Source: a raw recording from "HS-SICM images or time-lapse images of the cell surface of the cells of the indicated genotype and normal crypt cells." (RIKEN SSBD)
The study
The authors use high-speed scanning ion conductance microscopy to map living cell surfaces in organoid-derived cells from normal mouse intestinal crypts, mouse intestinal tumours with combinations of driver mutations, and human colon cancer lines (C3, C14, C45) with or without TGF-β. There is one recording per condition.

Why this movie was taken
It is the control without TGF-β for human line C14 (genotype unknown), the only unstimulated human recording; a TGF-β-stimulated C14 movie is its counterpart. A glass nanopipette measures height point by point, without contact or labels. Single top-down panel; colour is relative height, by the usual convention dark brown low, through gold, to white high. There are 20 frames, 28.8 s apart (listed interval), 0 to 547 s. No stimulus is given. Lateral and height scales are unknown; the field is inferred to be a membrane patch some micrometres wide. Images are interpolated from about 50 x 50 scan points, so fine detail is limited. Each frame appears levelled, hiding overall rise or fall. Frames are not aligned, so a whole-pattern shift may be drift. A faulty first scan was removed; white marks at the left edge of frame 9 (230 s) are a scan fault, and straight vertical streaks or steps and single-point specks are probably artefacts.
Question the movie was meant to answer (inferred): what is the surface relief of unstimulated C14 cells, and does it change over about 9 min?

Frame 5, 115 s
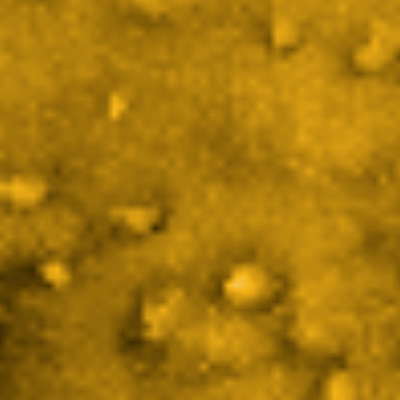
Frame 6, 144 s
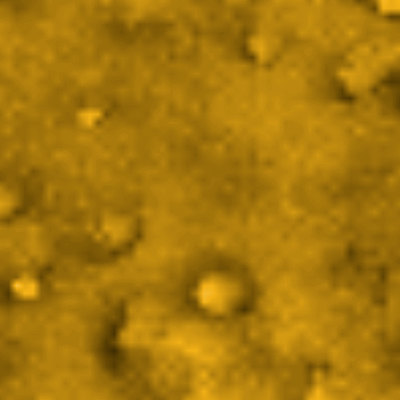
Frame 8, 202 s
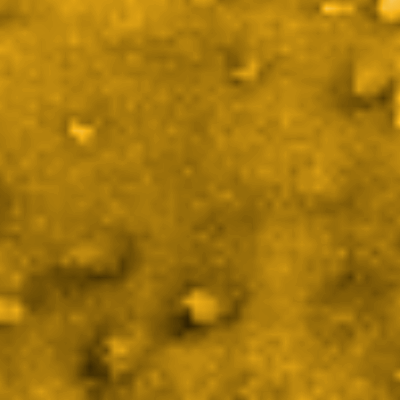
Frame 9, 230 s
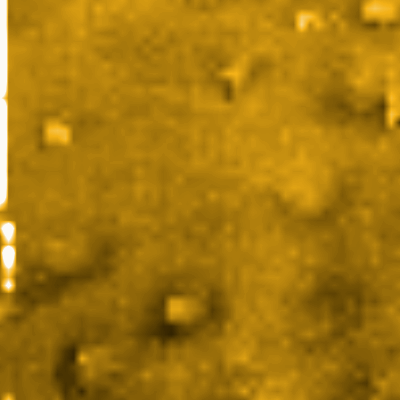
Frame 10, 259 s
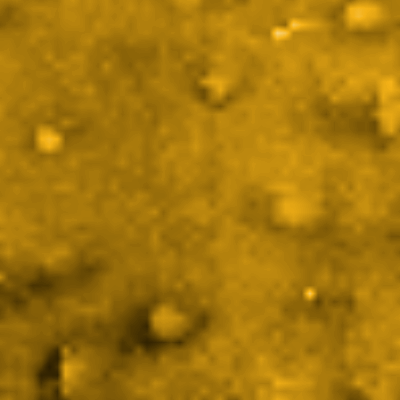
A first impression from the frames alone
The cell may carry two classes of protrusion: rounded bumps with a basal moat that rise and sink, and sharp moat-free ones that persist. Seen: the dome, second bump, re-formed knob and edge bump are rounded, have a low crescent or ring at their base, and change height within minutes. The small sharp knob can be followed by drift through essentially all 20 maps, and the thin ridge from about 173 s to the end. Both mostly lack a clear moat, although the ridge lies beside a moated bump in the same scan rows. A moat caused only by pipette lag should also surround sharp features as tall as these. Established: blebs and contractile bumps depend on the membrane detaching from its cortex and on cortical tension, whereas microvilli and microridges are held up by actin bundles. Inference: the height maps may separate two cortical architectures without labels. Caveats: narrow features are undersampled, and the small knob shows a dark spot beside it in the last two maps.

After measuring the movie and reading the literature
Cell-surface bumps: some moated, some not
On one patch of living human colon cancer cell surface, five of eleven tracked bumps sit in a hollow deeper than chance and four have none, but this does not follow their width or steadiness, so two separate kinds of bump are not established.

Two protrusion classes are not established. The claim needs a blind grouping, a test of one against two populations, and a second movie. Grouping the eleven tracked features by peak sharpness mixes moated and unmoated ones. Mixture fits prefer one population here but two in the TGF-beta movie, where only two of 83 tracks could be followed. Reversed scans, finer sampling and markers are not available.

What is seen is a difference in moat depth. Five of seven moated features, the re-formed knob only just, are deeper than random surface sites followed over time; none of four moat-free ones is. The edge bump and an early bump do not pass. At equal height, fifteen frames of three sharp features and fifteen of five moated ones almost separate.

The other traits do not follow. Half-height width is unrelated to moat depth. The moated top and edge bumps are as steady as the knob and ridge. Relative variability does correlate with moat depth, as the first reader suggested, but this largely disappears once mean height is allowed for, and absolute variability shows no link. The edge bump gains its moat during the film. Lifetimes are cut off by drift, so persistence cannot be compared properly.

Could the processing or scanning make the moats? In part. All seven moated features are darker on the lower-left side, slopes are skewed one way in both movies, and several rings deepen together. The dome's moat also deepens modestly as it rises. A lag or tilted tip predicts these. It does not easily explain sharp features of comparable slope without moats, the dome's complete ring, or the small knob's opposite dark side. Levelling, interpolation and the colour scale limit absolute depths; line-by-line zeroing is unlikely. Simulation suggests coarse sampling alone would not erase a dome-like moat, though it does not model tall narrow features fully.

The best reading is one varied population, with groove and tip effects contributing. Blebs against actin-supported protrusions is untested inference. The source paper was not found. The nearest text opened, a review, describes SICM of microvilli forming ridges and isolated structures; what remains new is only the moat comparison, in one patch of one cell line.

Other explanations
1. Two cortical architectures, bleb-like against actin-bundle-supported (about 15%). For: near-separation at matched height in 3 against 5 features; CV correlation; a dome profile shrunk to 0.6 keeps a moat of -8.8 in simulation. Against: blind grouping fails, CV link vanishes given height, 1 bump crosses, no marker.
2. Pipette lag, tip shape or tilt (about 15% as whole cause; probably contributes). For: the moat is deeper on the lower-left half in 7 of 7 moated features (for example edge bump -8.6 against -0.5); dz/dx skew has one sign in 19 of 19 frames of both movies, while dz/dy does not; rings deepen with time in the knob (rho -0.71), re-formed knob (-0.92) and edge bump (-0.90); the dome's moat does deepen with height (slope -0.30 per level, p 0.009; unnamed bump has the opposite sign, rho +0.92). Against: sharp features with comparable slopes (means 15.8-21.5 against 14.8-20.5) lack moats; the dome's fitted moat is about -9 at zero height (extrapolated), and the dome is ringed on both halves (-10.3, -15.9); the small knob's darker half is the opposite one.
3. Local context (contributor): groove for the dome and neighbours; a tall neighbour for the ridge.
4. Adherent particles for the sharp features (about 5%): they co-move with the surface, which does not exclude this.
5. Endocytic bulge beside a pit (about 5%): a transient protrusion precedes clathrin-pit closure in SICM; scale unknown, and these bumps last minutes.

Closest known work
Nearest opened: PMC3544149 (passages read), a review: SICM of living renal cells shows microvilli forming ridges or breaking into isolated structures. Same: time-lapse SICM of small protrusions and ridges. Differs, and what is left: moat depth compared between protrusions on one surface, which those passages do not report. 
PMC7961864 (passages read): osteoblast ruffles and tail-like protrusions of uncertain identity; no moat measure in passages read. 
PMC13087940 (passages read): review; high-speed SICM of microvilli on A431 cells, drug-induced blebs, slope artefacts from pipette geometry. 
PMC13334630 (passages read): SICM with fluorescence; protrusion preceding clathrin-pit closure, with marker. 
PMC12454638 (passages read): SICM artefacts and pipette shape. 
PMC3522950 (passages read): scan modes, microvilli life cycle. 
Not opened (openings only): PMC4592969 ezrin and membrane tension; PMC6056535 abLIM1 and blebbing; PMC10830128 ARHGAP18-ezrin. PMC3352948 is not in the open collection.

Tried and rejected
- Blind shape grouping: does not recover the classes. 
- Steadiness as CV: correlates with moat, but mostly through mean height. My first draft omitted this and wrongly said the dome's moat did not follow its height; it does, weakly. 
- A single-frame random null (5th percentile -5.9, 2.5th -7.4) was replaced by a multi-frame site null. 
- Mixture fits including width find two components because broad swells are detected. 
- Undersampling: simulated moat survives to 0.5 scale; the 0.4 case failed. The simulated profile also loses height, so it does not model tall sharp features fully. 
- Line levelling: row and column means vary, so lines were not zeroed individually. 
- TGF-beta alignment first failed at the black frame, then was run. 
- Independent linking of narrow peaks in the main movie gave 11 tracks of 3 or more frames (of 30), ring depths -14.3 to 0.0. 
- Weak tracks: the second bump in frames 19-20, the early bump after frame 2, and the re-formed knob at its lowest (5.9 levels).

